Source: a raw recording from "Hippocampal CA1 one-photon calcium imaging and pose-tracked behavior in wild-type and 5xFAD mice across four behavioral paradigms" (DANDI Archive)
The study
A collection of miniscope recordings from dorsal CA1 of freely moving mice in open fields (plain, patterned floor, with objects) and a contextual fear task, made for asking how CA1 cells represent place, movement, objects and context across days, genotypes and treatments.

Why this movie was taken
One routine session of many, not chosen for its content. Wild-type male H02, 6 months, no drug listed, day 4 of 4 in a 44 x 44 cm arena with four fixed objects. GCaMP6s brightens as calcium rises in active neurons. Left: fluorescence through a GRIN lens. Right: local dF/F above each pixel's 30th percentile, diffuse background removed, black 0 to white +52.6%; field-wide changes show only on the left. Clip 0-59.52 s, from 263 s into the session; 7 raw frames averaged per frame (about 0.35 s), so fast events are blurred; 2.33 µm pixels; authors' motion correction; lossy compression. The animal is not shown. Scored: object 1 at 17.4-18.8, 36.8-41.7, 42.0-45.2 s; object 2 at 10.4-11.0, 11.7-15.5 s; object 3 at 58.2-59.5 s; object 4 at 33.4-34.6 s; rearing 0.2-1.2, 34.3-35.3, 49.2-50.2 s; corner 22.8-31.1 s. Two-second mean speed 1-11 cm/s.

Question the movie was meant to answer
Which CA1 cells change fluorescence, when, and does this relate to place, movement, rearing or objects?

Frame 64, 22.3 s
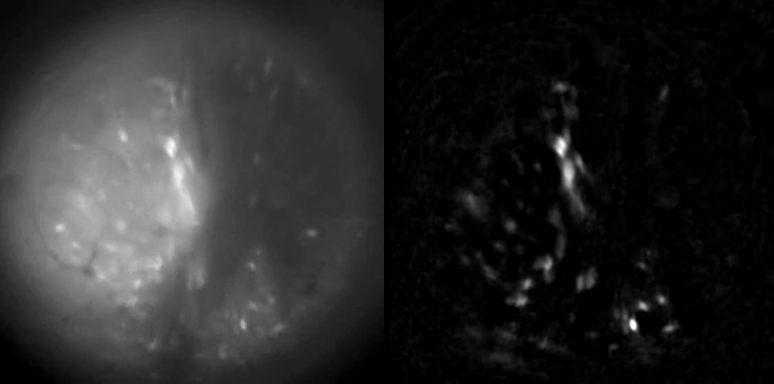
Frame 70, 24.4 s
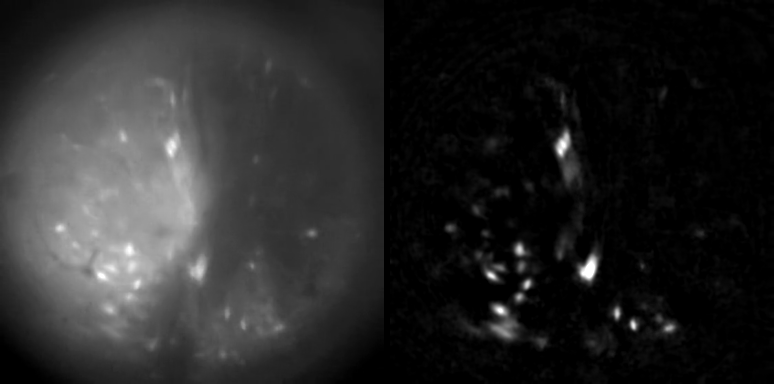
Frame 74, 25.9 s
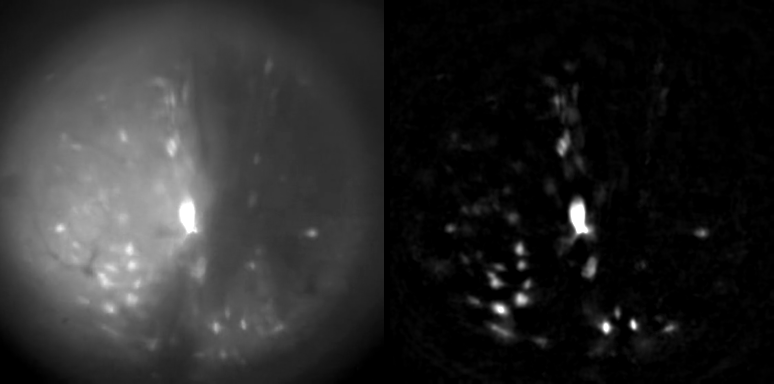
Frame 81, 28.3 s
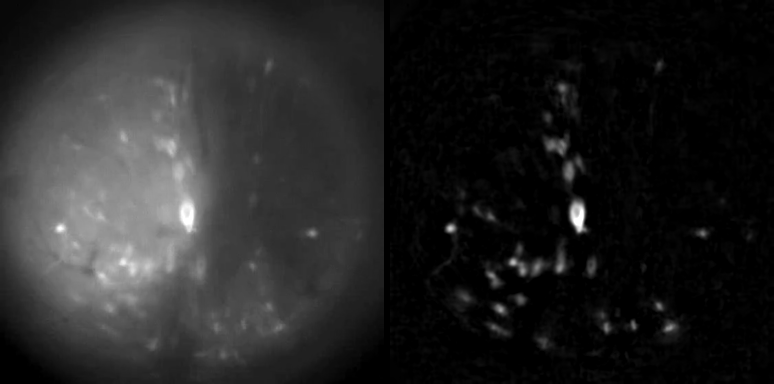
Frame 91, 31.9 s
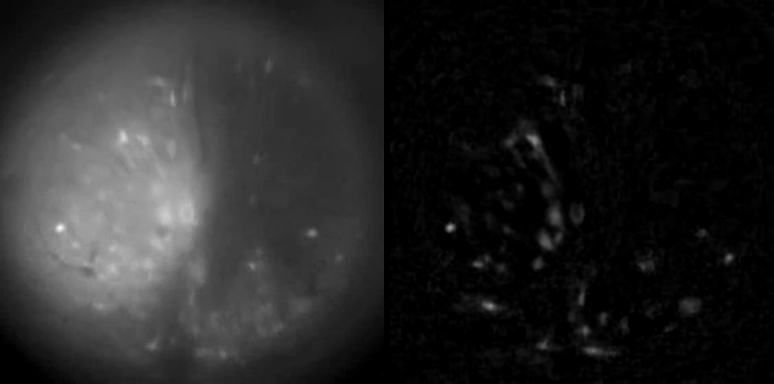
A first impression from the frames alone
The largest burst of the minute leaves a persistent hollow body too big for one sharply focused pyramidal soma. Seen: the source goes from faint (24.8 s) to beyond the display limit (25.2 s) and holds to about 27.6 s. It then resolves into a bright rim with a dim centre that keeps its place and size to 32.2 s. The raw panel shows the same ring at 28.3-30.5 s, so background removal in dF/F did not create it. The hazy patch at 3.9-6.7 s overlaps this spot, so the source may have been weakly active earlier. Knowledge: GCaMP6s usually stays out of the nucleus, which gives a dim centre, and a heavy calcium load clears slowly. Inference: it could be a large or locally magnified neuron, several cells around a gap, or a one-off plateau-like event. A plateau that starts a new place field would predict firing at the same position on later passes.

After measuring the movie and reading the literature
Big hollow body is probably one ordinary neuron
The large glowing ring left after the minute's biggest flash is most likely one nerve cell with a dark nucleus and visible branches; similar hollow bodies appear nearby in the same mouse on another day, but why cells there look so large is not settled.

A body near the field centre lights up at 24.8-25.2 s, exceeds the display limit to about 27.6 s and fades by about 32 s. As it comes back into range, a bright rim with a dim middle is seen in raw fluorescence and dF/F. The first reader's description holds, for one event of one body. Clipping makes it look solid first, so when the hole appeared is unknown; background removal or averaging would not make a ring that persists in raw frames. The earlier haze has a different footprint, correlation 0.36-0.64.

Cause is inferred, not seen: there is no nuclear marker, z-stack or unaveraged trace. The pear shape, stalk and branches suggest one neuron with an unlabelled nucleus. Rim and core share an uneven decay, and one spatial pattern carries 99.4% of ring energy, against 93.9% for a multi-cell false ring in mouse H23. Blur weakens both tests, and synchronous cells would pass. I put one neuron at 85%.

Its nominal size, 34 by 69 um with taper, is too large for a pyramidal soma. In this mouse, profiles widen toward the centre on both days with this site excluded (Spearman -0.31, 181 sites; -0.40, 165 sites), and day 1 shows two other hollow bodies 40 and 43 um across. H23 and H33 show neither. Several measurements go against a simple magnified centre. Cell spacing does not widen there (+0.10 and +0.15, the wrong sign). On day 4 only 1 of 36 other central sites reaches 30 um, though 7 of 24 do on day 1. One distant day-4 site is 40 um. So a regional tendency is likely (65%), while lens magnification (30%), depth, tilt or blur, and a truly large cell all remain open.

The plateau idea is neither supported nor excluded. The burst covers the largest area, but three smaller sites stay saturated 13-15 frames against its 11. Its decay, about 1.4 s, is second fastest of nine sites, which argues against slow clearance. The footprint matches well only at frames 71-92 and in 0 of 169 day-1 frames. The clip holds one scored corner bout and no return, so a new place field cannot be tested. Large solitary CA1 transients often form no field (PMC12483510).

The nearest known result is cytosolic GCaMP with a dark nucleus (PMC9699699). The record does not mention such cells and no source paper was found. What remains is a real but ordinary observation in one mouse.

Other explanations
(a) Several cells around a gap: about 10%. Against: smooth closed rim, shared stalk, rank-1 time course; the H23 multi-cell ring breaks into separately changing blobs. Not excluded: synchronous touching cells under one-photon blur.
(b) A truly large neuron (for example an interneuron) at true scale: about 20%, within the 85% for one neuron. Raised because spacing does not show magnification and day-4 neighbours are mostly smaller. Against: two other hollow bodies of similar size nearby on day 1. Cell type is untestable here.
(c) Different depth, tilt or side-on orientation near the centre, or blur: about 35%, within the 85% for one neuron; untested.
(d) Background-removal, averaging or clipping artefact as the source of the ring: under 2%; it is in the raw panel over about ten frames. Clipping does make the body first look solid and flat-topped.
(e) Defocus ring: about 3%; sharp asymmetric shape with processes speaks against it.
(f) Plateau-like burst: about 10% that a plateau drove it; not testable. For: abrupt, large, at least 2.5 s. Against: smaller cells saturate longer, the decay is not slow, clipping hides the amplitude and 0.35 s averaging hides the bursts. A new place field cannot be tested: the clip has one scored corner bout and no return.
(g) Slow clearance of a heavy calcium load: under 5%; second fastest of 9 sites.

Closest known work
Nearest: PMC9699699 (opened, passages): sorts GCaMP neurons by nucleus/cytosol ratio, above 0.8 counted as nucleus-filled. Same: a dark nucleus is expected when GCaMP stays in the cytosol. Differs: GCaMP6m and related sensors, cortex and culture, not a one-photon CA1 miniscope. What is left as new: only that such a hollow profile is visible in this recording, which is a detail of one implant.
PMC12048154 (opened, passages): magnification of GRIN microendoscopes varies with radius, so nominal pixel size can mislead. Differs: two-photon endoscopes, mainly the corrected ones; my spacing test does not support it here.
PMC12483510 (opened, passages): large solitary CA1 transients often form no place field. Differs: head-fixed two-photon with many laps.
PMC13247236 (opened, passages): large plateau-like calcium events precede odour fields. Differs: repeated trials, absent here.
PMC8775446 (opened, passages) and PMC12068630 (opened, passages): context only; nothing on this in the passages returned.

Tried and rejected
Local magnification as the leading cause: dropped from my first version, since spacing does not follow size. Recovering the clipped peak from surrounding pixels failed: halo and soma did not keep a fixed ratio. A second body on day 4 (near 271,200, frames 81-85) looks ring-like by eye, but the detector missed it and its profile has no clear central dip, so it is not counted. The detector finds the reported ring (positive control) and also flags a false multi-cell ring in H23. Day-1 bright speck near (224,195) is fixed and not the cell. Place or object tuning was not attempted: one event.

